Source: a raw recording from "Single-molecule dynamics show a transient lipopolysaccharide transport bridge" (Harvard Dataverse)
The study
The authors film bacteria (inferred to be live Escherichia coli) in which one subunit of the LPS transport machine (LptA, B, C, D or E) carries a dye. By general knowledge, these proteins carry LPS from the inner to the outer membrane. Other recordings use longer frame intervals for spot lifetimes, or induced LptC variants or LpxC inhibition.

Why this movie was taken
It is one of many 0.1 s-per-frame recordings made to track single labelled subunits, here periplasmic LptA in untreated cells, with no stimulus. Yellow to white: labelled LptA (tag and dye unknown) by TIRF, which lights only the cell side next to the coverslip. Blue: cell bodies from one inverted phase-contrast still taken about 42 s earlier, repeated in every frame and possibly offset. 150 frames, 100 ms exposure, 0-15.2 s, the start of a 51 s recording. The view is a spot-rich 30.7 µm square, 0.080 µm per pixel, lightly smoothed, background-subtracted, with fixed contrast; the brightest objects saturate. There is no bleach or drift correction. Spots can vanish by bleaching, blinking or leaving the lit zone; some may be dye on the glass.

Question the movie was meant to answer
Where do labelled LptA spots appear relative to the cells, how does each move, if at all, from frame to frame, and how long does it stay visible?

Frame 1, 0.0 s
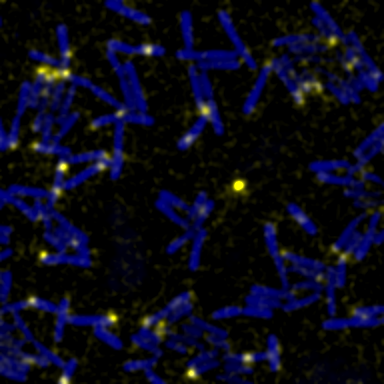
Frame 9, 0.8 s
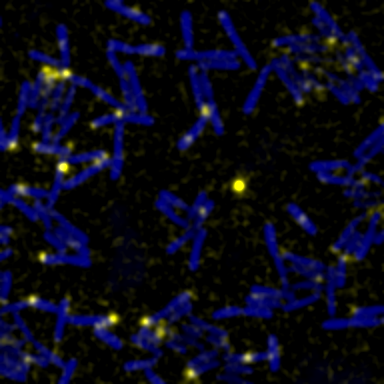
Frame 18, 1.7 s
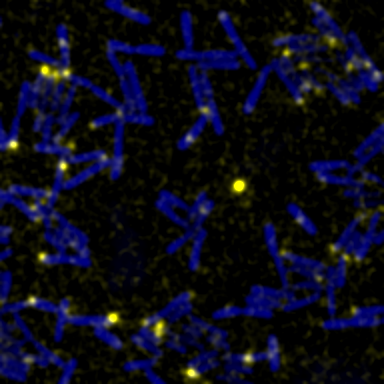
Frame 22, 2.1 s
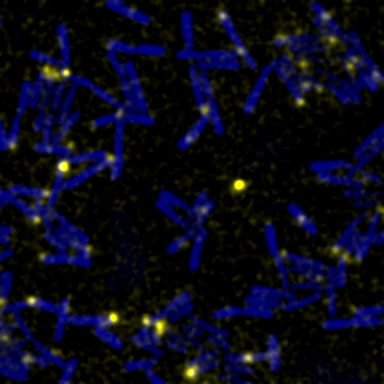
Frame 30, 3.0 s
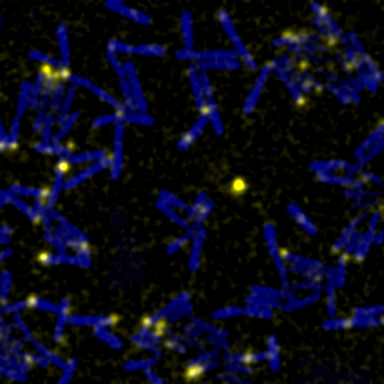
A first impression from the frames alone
LptA splits into a fast-turnover and a long-held population, and outlasts LptC at fixed sites. Measured: about 60% of bright LptA spots have a spot at the same site after 1 s and 37% after 10 s (55% and 29% in a second LptA recording), against 24% and 10% in one LptC recording. If all spots shared one exit rate, 60% at 1 s would leave under 1% at 10 s, so at least two classes or strong recurrence are needed. In the frames, spots that last a few tenths of a second sit near others held for the whole 15 s. Inference: if bridges were stable end to end, LptA and LptC should persist alike. The gap could mean that LptA stays docked on the outer-membrane side (LptD/E) while the LptC end is looser, or that several LptA share a site. Different labelling density, dye behaviour or detection threshold could also cause it.

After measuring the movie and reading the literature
LptA stays put while LptC wanders
In these bacteria, most LptA spots that can be followed for two seconds stay at one place while most such LptC spots drift, so LptC leaves a spot mainly by moving away and the films do not measure how long the two stay bound.

What was not possible comes first: no fixed-cell, matched-dye, longer-interval or two-colour movie was available, so bond lifetimes, anchors and bridges are untested.

LptA carries LPS across the periplasm from inner-membrane LptC to the outer-membrane pore LptD/E (established). The first reader saw LptA spots persist at fixed sites more than LptC, with fast and held classes.

The persistence gap is real. On cells, 55-60% of LptA spots have a spot at the same place after 1 s in three recordings, against 16% in two LptC recordings; at 10 s the figures are 29-35% and 4%. Chance is 0-2%, and the gap survives density matching. Fifty-one of 334 on-cell LptA sites are occupied at least half the time, against 5 of 309 for LptC; few lie off cells. But most LptA sites are not held, and counting spots frame by frame gives held ones extra weight. Counted per arrival, LptA and LptC last equally at 1 s; only beyond about 3 s does LptA lead.

Two LptA dwell classes are less secure. The fit favours two rates in LptA and one in LptC, but bridging dark gaps and a stricter threshold shrink it: the main movie keeps it, 005 and LT23 become marginal, and one LptC movie then scores as high as 005. Blinking or several molecules at a site may contribute.

The interpretation needs changing. Of tracks followed for 2 s, 116 of 131 LptA are confined against 26 of 104 LptC; LptA displacement is flat while LptC's grows, also with strict linking. So LptC leaves its site mainly by moving, and the site measure compares a visible, mostly bound pool with a mostly diffusing pool. Free LptA may be too fast to see at 100 ms, which biases LptA toward bound molecules (inference). I first read LptC tracks as switching between bound and free; simulated diffusion does nearly the same, so I withdraw that.

The gap thus does not show that the LptC end of a bridge is loose. Excess LptC outside bridges would do as well, and PMC12644819 credits the source paper with linking excess LptC to incomplete bridges. The nearest paper I opened, PMC11912417, shows immobile outer-membrane proteins, so an outer-membrane anchor for LptA is plausible, but the LptD movie has too few spots to test it.

I could not open the source paper. Its title and record make mobility and lifetime of these subunits its subject, and I recall, unverified, 5-10 s bridges of two types. The finding is real, expected and most likely already plotted there; the LptA-stub reading stays open and untested.

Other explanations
1. Spot density or threshold makes the LptA-LptC persistence gap: largely excluded (12 spots per frame, several thresholds), 5%. Threshold choice does affect the two-class fit.
2. Dye on the glass is the held LptA class: held sites are on cells 51, off cells 4, at densities of 0.062/0.034/0.079 against 0.002/0/0.004 per um2, 5%. Against this exclusion: off-cell LT23 spots persist about as well (63% at 1 s), though few. Dye or aggregates stuck inside or at cells are not excluded, 20%.
3. Bleaching or blinking sets the dwell times or makes the fast class: steps and returns are seen and gap bridging weakens the fit, 40% for the fast class. It cannot explain LptC motion.
4. Refilling of fixed sites: 11-14 points of LptA presence at 10 s; contributes.
5. Several LptA at a site: extra steps on a baseline at some traces, 40% at some sites; not counted.
6. Linking errors fake LptC motion: excluded as the main cause by tight and ambiguity-free linking, 5%.
7. First reader's docked LptA with a loose LptC end: compatible, 20-25%, untested. Excess unbridged LptC fits equally.

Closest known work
Nearest opened: PMC11912417 (passages): outer-membrane proteins and LPS are immobile and LptD is clustered. Same: a fixed outer-membrane side. Differs: no LptA or LptC dwell or tracking. Left over after it: LptA spots confined in 116 of 131 tracks, LptC in 26 of 104, which the source paper probably already contains.
PMC10842706 (source; tried, not openable): by title and record, same molecules tracked; details unverified.
PMC12644819 (opened in passages): excess LptC and incomplete bridges; structure and genetics, no tracking.
PMC8727689 (opened in passages): LptA needs inner- and outer-membrane docking sites; bulk protein levels.
PMC11898776 (opened in passages): bulk LPS delivery, not Lpt protein tracking.
PMC10794137 (opened, word search without match), PMC12738788 (opened, nothing relevant), PMC13742822 (opened, short text, no match).

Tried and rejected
Chance overlap, density matching, thresholds 30/50/70, on/off-cell split, drift, duplicate frames; strict and ambiguity-free linking. Reversible capture and a stationary LptC minority: not better than simulated pure diffusion in a cell-sized box, so the slow share of 24-35% from a two-component jump fit is not taken as a state. At threshold 30 the noisier LT23 gives only 30% at 0.2 s and 24% at 2 s. LptD could not serve as a fixed reference.
Could the processing produce it? Crops are spot-rich, smoothed, enlarged 2x, clipped at zero, each with its own contrast, and cover the first 15 s. Crop choice could favour fixed bright spots, and contrast changes what a given threshold means, so absolute percentages are not comparable between movies. It would have to make LptC displacement grow with time and LptA stay flat in three LptA and two LptC movies, which is unlikely. Per-frame counting does inflate held spots (see details).

